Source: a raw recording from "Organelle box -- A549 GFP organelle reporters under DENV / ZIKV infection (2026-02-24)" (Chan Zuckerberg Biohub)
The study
Live human A549 lung adenocarcinoma cells, each well carrying one GFP-tagged organelle marker, were imaged in 3D every 6 hours on a spinning-disk confocal, either uninfected or infected with dengue or Zika virus. The collection pairs organelle reporters with label-free phase images across these conditions.

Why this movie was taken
It is one field of an uninfected control well (A1), among 18 uninfected, 8 dengue and 9 Zika fields with this marker. Nobody chose it for what it shows, and it may be uneventful. Left: GFP-tagged MAP4, a marker for microtubules, as the archive's maximum projection, which may not span the cells' whole depth; it is shown at gamma 0.7 and the brightest parts can saturate. Right: the same field in label-free phase, reconstructed from brightfield, one plane only. Scale 0.352 µm per pixel. There are only 4 frames, at 0, 6, 12 and 18 h after the first; cells can move, divide or detach unseen between them. Filming began a few hours after virus was added to the infected wells; this well is an uninfected control. Nothing was corrected for bleaching, drift or focus. Machine-predicted nucleus and membrane channels are not shown.

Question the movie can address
What do the microtubule marker, cell shape and cell number look like in uninfected cells over 18 h, as a reference for the infected wells?

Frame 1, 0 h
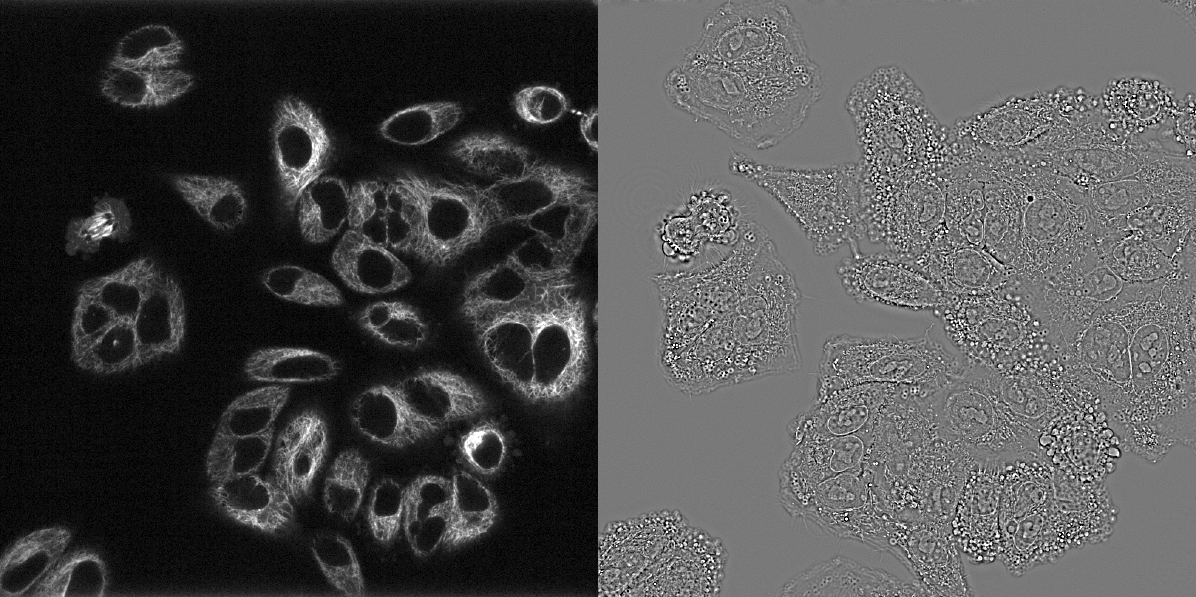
A549 cells are lung adenocarcinoma epithelial cells that grow as flat, adherent islands, and their microtubules carry organelles and vesicles, help position the nucleus and rebuild into a spindle at division. MAP4 binds along the microtubule lattice and stabilises it, so MAP4-GFP reports the polymer network. In other work, Zika virus gathers microtubules at the core and around a perinuclear viroplasm (PMC8699624); this uninfected well shows what growth and time in culture do without virus.

At this first time point most cells are in interphase, with fine, curving microtubules densest around nuclei that exclude MAP4. Phase shows granular cytoplasm and thin margins reaching beyond the MAP4 signal, either because microtubules are sparse there or because the projection misses the basal layer. These margins already join most cells into one sheet, with a few separate islands and open substrate around it, so dark gaps in MAP4 are not all bare ground. One large cell appears binucleate, with microtubules running between its two nuclei, though two tightly apposed cells could look similar. A lower cell has two nuclei and a small third body, probably a micronucleus.

At the left, a rounded, two-lobed, blebbing cell has concentrated MAP4 into bright parallel bundles, probably a late-anaphase or telophase spindle, although a dying cell is possible. Near the right edge, beads of MAP4 link two rounded cells, probably the bridge of a recent division. Another bright rounded cell carries surface blebs, so weak adhesion and stress remain open.

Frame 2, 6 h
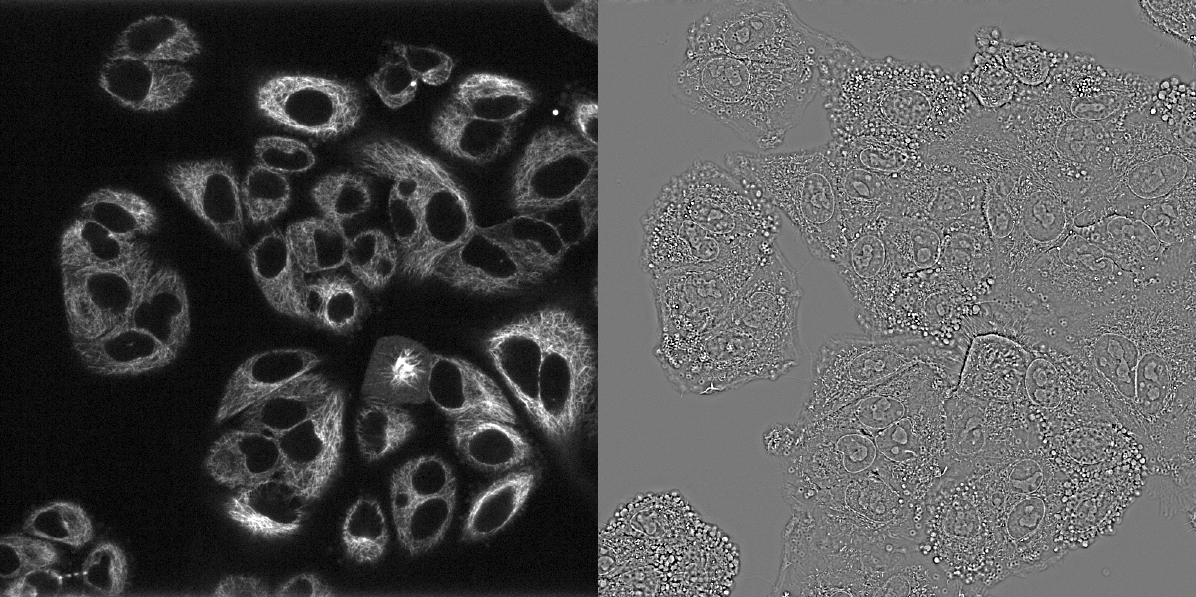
The uninfected population keeps cycling and spreading. One cell, in the middle of the sheet, has entered mitosis: its interphase lattice is gone, MAP4 has collected in a compact radial array with diffuse signal around it, and no nuclear void remains. This is probably a prometaphase spindle, seen obliquely or still organising, as mitotic kinases release part of the MAP4 from microtubules. A monopolar spindle could look similar. The cell's still-angular outline suggests incomplete rounding, and retraction fibres fan from its free edge as it draws in.

At the left, the bright two-lobed cell is replaced by two spread cells with interphase arrays, joined to the island below. That favours completed division over death. Near the top edge, a small pair shares a bright MAP4 spot, possibly a midbody, and in the lower-left island a beaded MAP4 bridge links two cells, suggesting two more recent divisions. The bridge near the right edge is gone; a single bright MAP4 body close to its place could be a midbody remnant.

The large cell still holds two nuclei separated by a thin microtubule line, supporting but not proving binucleation. Phase shows cell cover rising from about 62% to 73% of the field through spreading, migration and probably added daughters, with no general loss of microtubules.

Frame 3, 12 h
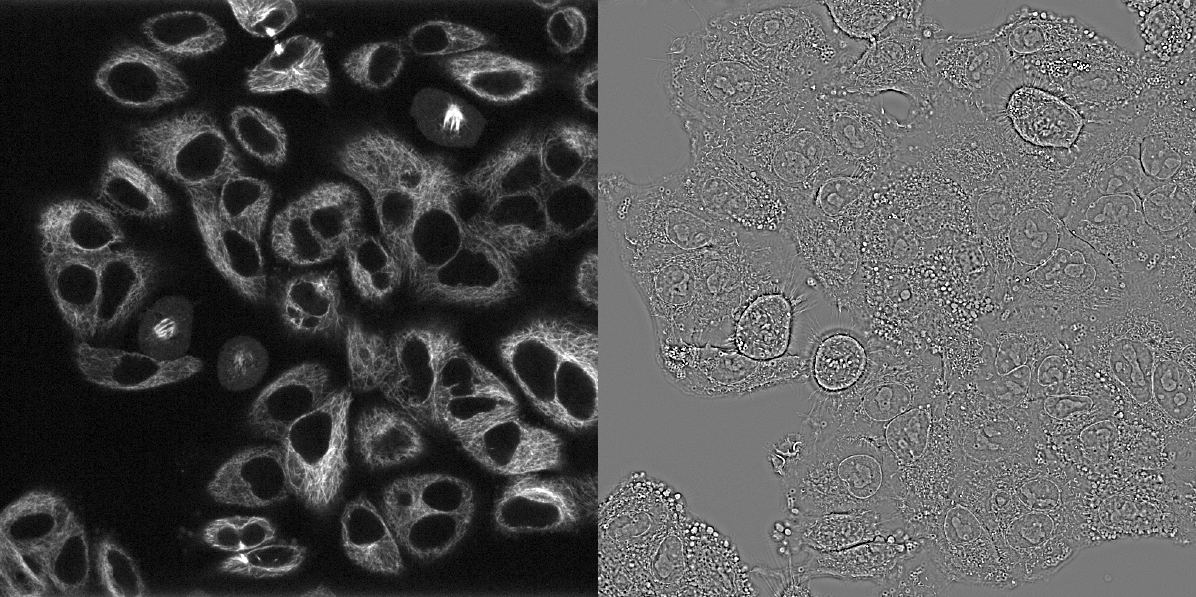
The uninfected population is now clearly proliferating: three cells are in mitosis together. Each has lost its interphase lattice and nuclear void, leaving dim diffuse MAP4 around a compact spindle, as expected because Cdk1 phosphorylation of MAP4 is reported to reduce its ability to stabilise microtubules (PMC5778756). The two brighter spindles have parallel bundles, probably near metaphase, although chromosomes are unlabelled; the third has similar diffuse MAP4 but a much weaker spindle, so it is probably tilted, out of plane or still assembling rather than low in reporter. Phase shows all three rounded up, with fine retraction fibres around each, so these cells are still tethered to their former adhesion sites rather than simply detaching.

The earlier spindle in the middle of the sheet has given way to interphase arrays, making prolonged monopolar arrest less likely. Two tightly apposed nuclei now lie close to its place, possibly its daughters or one binucleate product. Close pairs at the top and bottom carry bright MAP4 spots between or beside them, probably midbody bridges.

Neighbouring islands have merged into a broader sheet, and the large cell keeps its two nuclei, strengthening the binucleate reading. The lower cell keeps two nuclei and its probable micronucleus, and one small central cell has several voids, possibly vacuoles or micronuclei, so abnormal-looking cells occur without virus.

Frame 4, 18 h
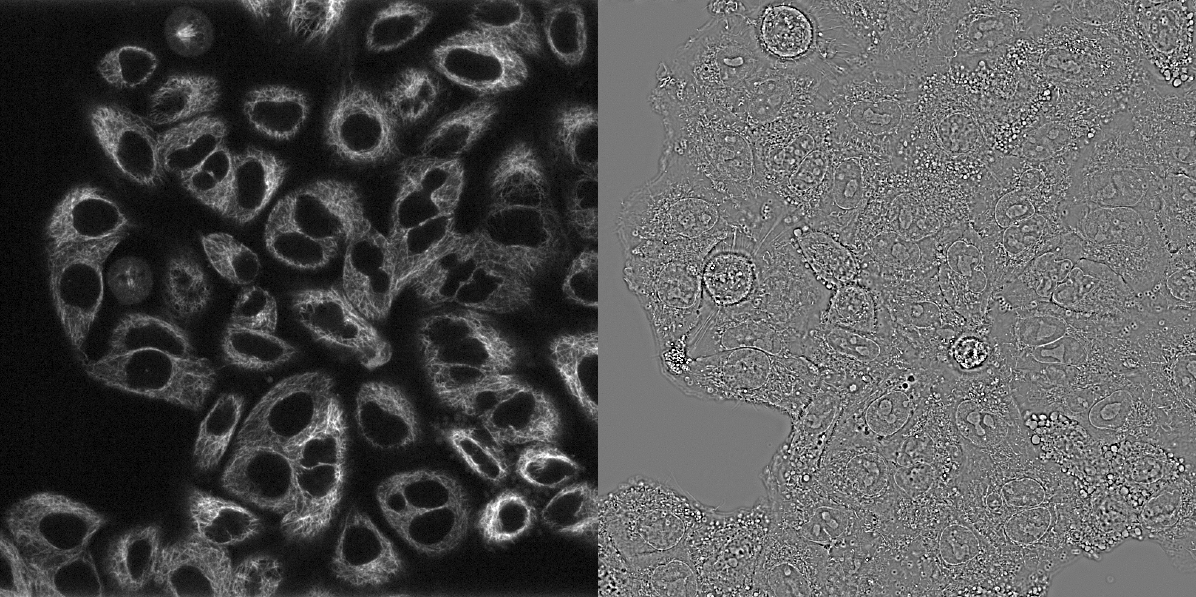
The uninfected sheet is still cycling. The three mitotic cells seen at 12 h no longer stand at their sites, where cells now have interphase arrays. This fits completed division, though 6 h gaps prevent linking daughters to parents. Two other cells look mitotic: one at the top edge has a compact aster-like spindle and retraction fibres, and one at the left is rounded with dim, diffuse MAP4 and only a faint spindle. The left cell could be one of the earlier three, displaced and delayed.

The bright spots in the close pairs are no longer evident, as expected after abscission, although these pairs may have moved.

Phase shows the lower-left island joining the main sheet as growth and spreading close the gaps. One central cell has a bulb of diffuse MAP4 matching a small, dense, rounded body in phase, perhaps a large bleb or early death.

Several cells have lobed or paired nuclear voids threaded by microtubules, and a lower cell keeps its multiple voids. Such nuclear irregularity therefore cannot alone indicate infection, while interphase networks remain intact.

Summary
A549 cells use interphase microtubules to organise organelles and keep shape, then dismantle the array and build a spindle to divide. MAP4-GFP follows both states because MAP4 binds the polymer, and in other work phosphorylated MAP4 detaches from microtubules (PMC6743305).

At 0 h most cells had dense perinuclear networks; thin margins joined most of them into one sheet beside a few separate islands, and one blebbing, two-lobed cell was probably in late mitosis. By 6 h two spread interphase cells occupied its place, and a cell within the sheet had a compact radial spindle. At 12 h three rounded cells held spindles in dim, diffuse MAP4, all tethered by retraction fibres. Probable midbodies or bridges linked other close pairs at 0, 6 and 12 h. At 18 h the sites of the three spindles held interphase cells and two others looked mitotic, though one could be an earlier cell displaced and delayed. Spreading, migration and division together merged the islands into a nearly continuous sheet. Interphase networks persisted throughout.

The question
The movie answers this partly. All four frames show the uninfected reference: fine, curving interphase microtubules around MAP4-free nuclei, and flat cells whose cover of the field rises from about 62% to 73, 82 and 86%, most clearly from 0 to 12 h. By eye, one, one, three and about two cells look mitotic at 0, 6, 12 and 18 h, so rounding, lost networks and dim MAP4 can be normal division. Cell number appears to rise, from roughly 40 to 47, 53 and nearly 60, but overlap, binucleate cells and migration across the field edge make this approximate. Six-hour gaps rule out lineage, division timing and death rates. One field cannot define the control range, and MAP4 intensity may include bleaching or focus changes.

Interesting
1. Nuclear irregularity. One large cell kept two nuclei from 0 to 12 h before lying partly outside the field, and a lower cell kept two nuclei and a probable micronucleus in all four frames. Others had lobed or multiple voids crossed by microtubules. Failed cytokinesis, or microtubules pressing into nuclear grooves, could explain this. Zika-infected astrocytoma cells often have bean-shaped nuclei beside the viroplasm (PMC8699624), so nuclear shape alone would be a poor sign of infection here. I am fairly confident of the shapes, not the cause. DNA and lamin staining with frequent imaging would separate these.

2. Refractile bodies. Phase shows some cells crowded with round bodies, mostly at free margins, at every time. The lower-left island is densely covered at 6 and 12 h but smoother at 18 h after joining the sheet, while cells at the lower-right margin are still crowded then. Many of the larger bodies at cell edges contain faint diffuse MAP4, which favours cytosol-filled blebs over lipid droplets or vacuoles, though smaller ones could be either. They may be linked to spreading or stress. The heterogeneity is clear; the trend is tentative, given one focal plane. Lipid and membrane dyes, plus annexin V, would test it.

3. Uneven mitotic MAP4. Some spindles are bright and bundled, others faint, yet the diffuse MAP4 around the three at 12 h is similar. That makes stage or tilt likelier than reporter level, but I am unsure which. A chromosome marker and full 3D stacks every few minutes would decide.

